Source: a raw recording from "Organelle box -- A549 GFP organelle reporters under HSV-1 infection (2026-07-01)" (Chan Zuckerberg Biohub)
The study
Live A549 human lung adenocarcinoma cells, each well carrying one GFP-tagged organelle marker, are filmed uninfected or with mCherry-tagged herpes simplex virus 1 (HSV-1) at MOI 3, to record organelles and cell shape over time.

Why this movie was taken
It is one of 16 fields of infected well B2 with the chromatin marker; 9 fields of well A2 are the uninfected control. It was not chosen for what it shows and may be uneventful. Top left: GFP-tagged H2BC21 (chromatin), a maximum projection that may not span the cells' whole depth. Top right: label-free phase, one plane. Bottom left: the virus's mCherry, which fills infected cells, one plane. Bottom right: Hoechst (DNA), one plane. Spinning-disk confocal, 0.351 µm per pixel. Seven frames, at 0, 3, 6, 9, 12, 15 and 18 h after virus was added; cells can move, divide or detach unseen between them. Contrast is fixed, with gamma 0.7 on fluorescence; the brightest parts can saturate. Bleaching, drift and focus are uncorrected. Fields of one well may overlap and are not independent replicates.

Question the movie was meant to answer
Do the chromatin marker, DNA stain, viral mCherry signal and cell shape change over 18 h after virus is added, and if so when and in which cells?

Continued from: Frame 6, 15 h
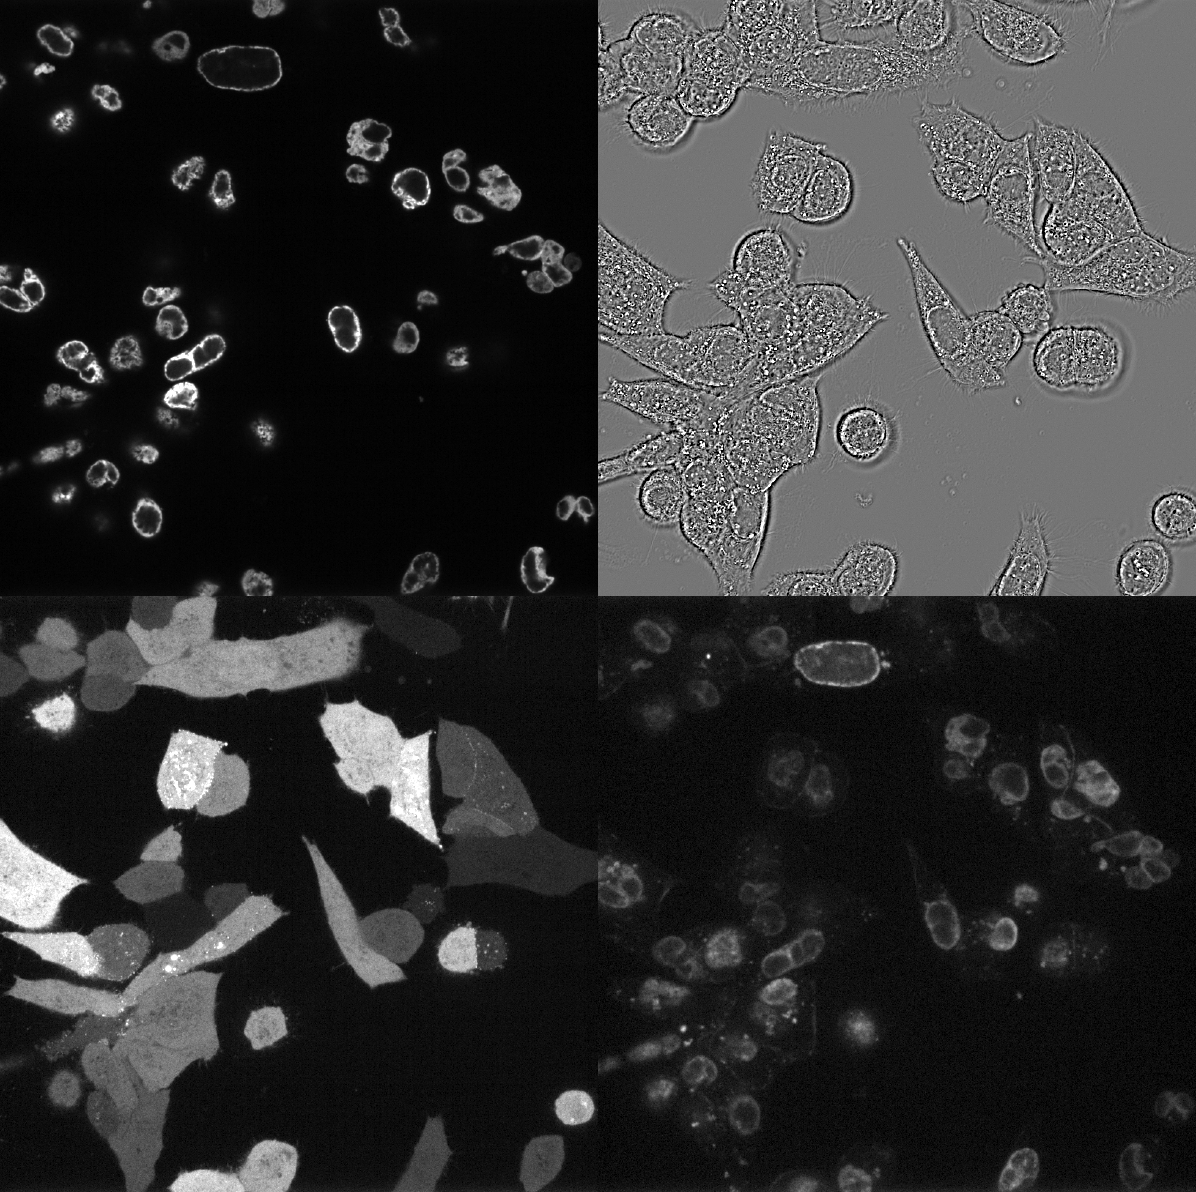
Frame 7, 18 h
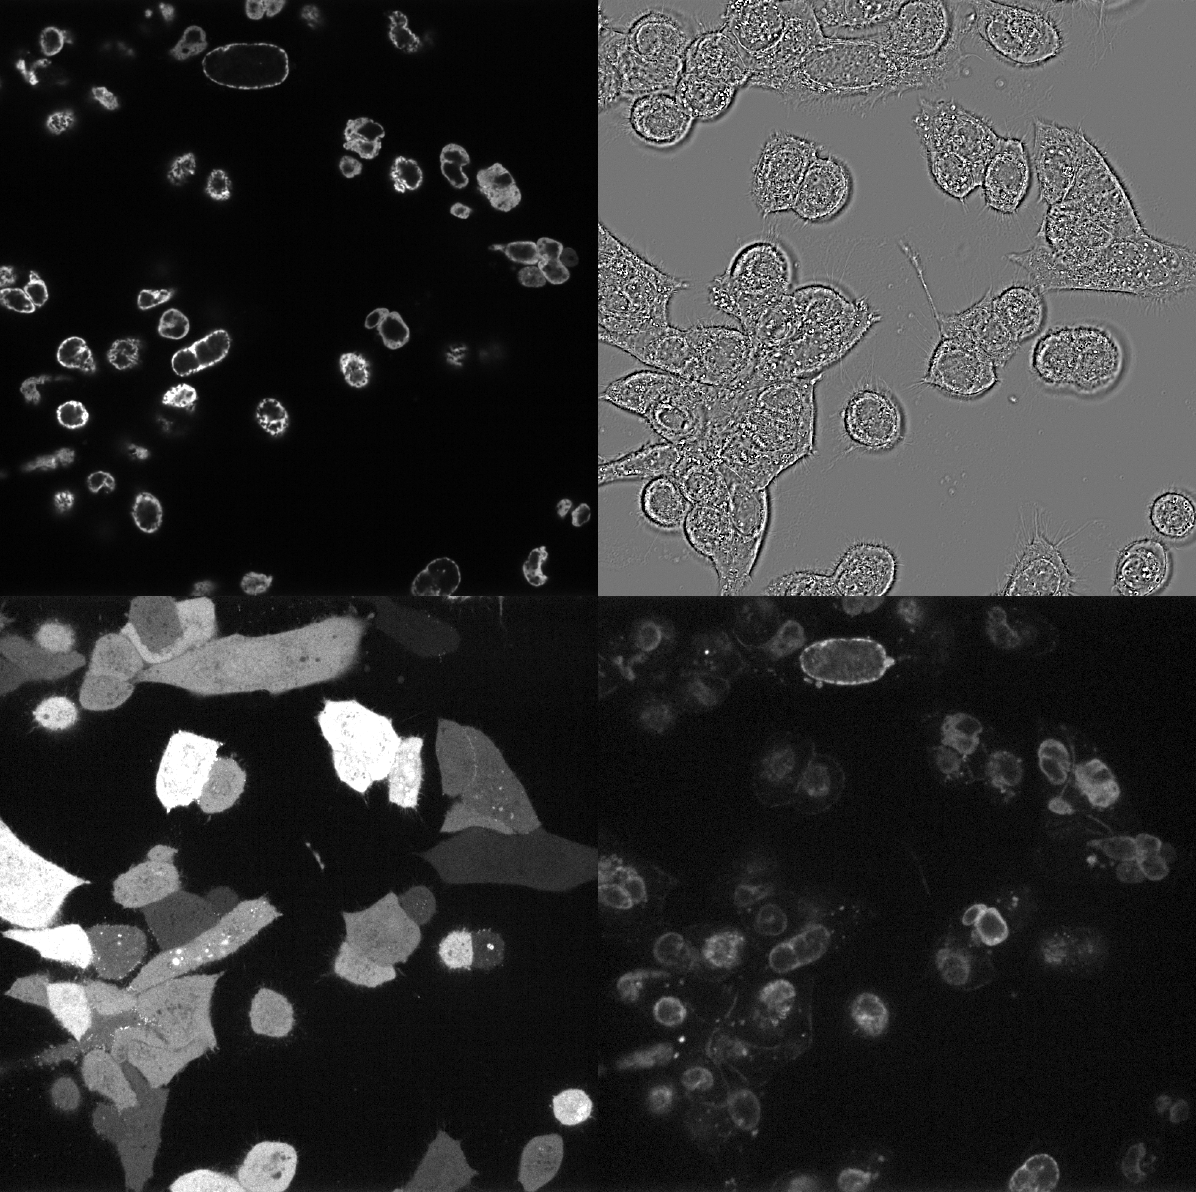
Infection enters its late phase here without visible lysis: some cells keep detaching their edges and some still gain viral protein, but their membranes retain it. The spindle cell has withdrawn its long arm, leaving mCherry-containing remnants along a retraction fibre, and its oval, rimmed nucleus has become smaller and clumpy. The bright upper-right cell has likewise lost its tail, and its shell-like nucleus is smaller with a beaded rim. Loss of adhesion tension probably lets these nuclei round up, though chromatin condensation could contribute. The spindle cell's round neighbour has spread, so retraction remains reversible or locally mechanical.

mCherry rises in the large upper-right cell and the central punctate cell to the display's ceiling, while the far-right cells stay dim. Their chromatin does not simply follow the reporter: the dimmest spread cell has several lobes or nuclei with large voids, beside one still mottled, and its brighter neighbours include both a hollow and a largely filled nucleus. Compartments can therefore expand with little reporter. A bright island cell with a ring-shaped nucleus is wedged across a moderate expresser still visible on both sides, so it more likely moved into the imaged plane than newly surged.

The lone rounded cell's nucleus now looks larger and open, so its apparent shrinkage at 15 h was probably largely focal. The bright–dim pair keeps its sharp boundary.

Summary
HSV-1 takes over the nucleus: its replication compartments expand and displace H2B to the nuclear edge in other work (PMC6832731). At 0 h these A549 cells were spread, with mottled H2B and background mCherry. By 3 h many had retracted, while viral mCherry was barely detectable in two cells. By 6 h a few cells expressed clearly, and several nuclei had H2B-poor voids. By 9 h expression was widespread and H2B formed rims around many voids, with Hoechst marking the same rims. By 12 h nearly every cell expressed. From 15 to 18 h some cells surged and others stayed dim. The large top nucleus became a nearly empty H2B shell; the dim far-right cell also had voided nuclei beside a mottled one. Cell shape changed both ways: some cells rounded, others re-spread, and the spindle cell withdrew its arm by 18 h. Most followed cells kept intact outlines and retained mCherry, so lysis was not evident, although cells could detach unseen between frames. One cell with condensed chromosomes at 3 h probably divided: at 9 h two matched small nuclei were joined by an H2B thread, best read as a chromatin bridge. No other mitosis was seen.

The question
Largely answered. All four readouts change. Retraction appears in many cells at 3 h and extends into the island by 6 h. Chromatin voids are clear in a subset at 6 h and common from 9 h. mCherry is above background in about a third of nuclei at 6 h, three quarters at 9 h and nearly all at 12 h, with large differences between cells. Three uninfected fields kept spreading, kept mottled nuclei, stayed at mCherry background and still showed mitoses late, whereas two other infected fields repeated the voids, mCherry rise and retraction by 6 to 9 h. This ties those changes to the infected well, though only one control well exists and the 3 h retraction was weaker in the other infected fields. Hoechst dims in controls too, but less by 6 h; rounding out of the single plane may explain the difference. Three-hour gaps make some cell identities uncertain.

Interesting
1. Chromatin voids can precede, or occur without, strong mCherry. The large top nucleus had voids at 6 h with little signal, and the far-right cell had them from 9 h yet stayed dim to 18 h, so replication may begin before the reporter accumulates. Moderate confidence; reporter maturation or weak late expression could contribute. Image ICP8 or EdU-labelled viral DNA, with and without a polymerase inhibitor such as acyclovir.

2. The top nucleus enlarges in outline from about 250 µm² at 6 h to 420 µm² at 12 h, then levels off. Its central H2B falls several-fold while its interior Hoechst persists. That could be histone-poor viral DNA. Moderate confidence in the mismatch, low in its cause, because out-of-focus dye light or flattening could contribute. Test with matched z-stacks, nuclear volumes and viral DNA FISH.

3. Touching cells stay out of step. The far-right cells are still dim at 18 h, and the bright–dim pair keeps a sharp boundary, with puncta in the dim partner. Onset of HSV-1 expression varied by more than 3 h between cells even at MOI 5 in other work (PMC5671993). Different viral dose, cell-cycle state or antiviral defence could explain the delay; the probable sisters were also late. The puncta may be transferred material or vesicles. Confidence is high in the difference, low in its cause. Test with faster imaging, capsid labels, neutralising antibody and an MOI series.

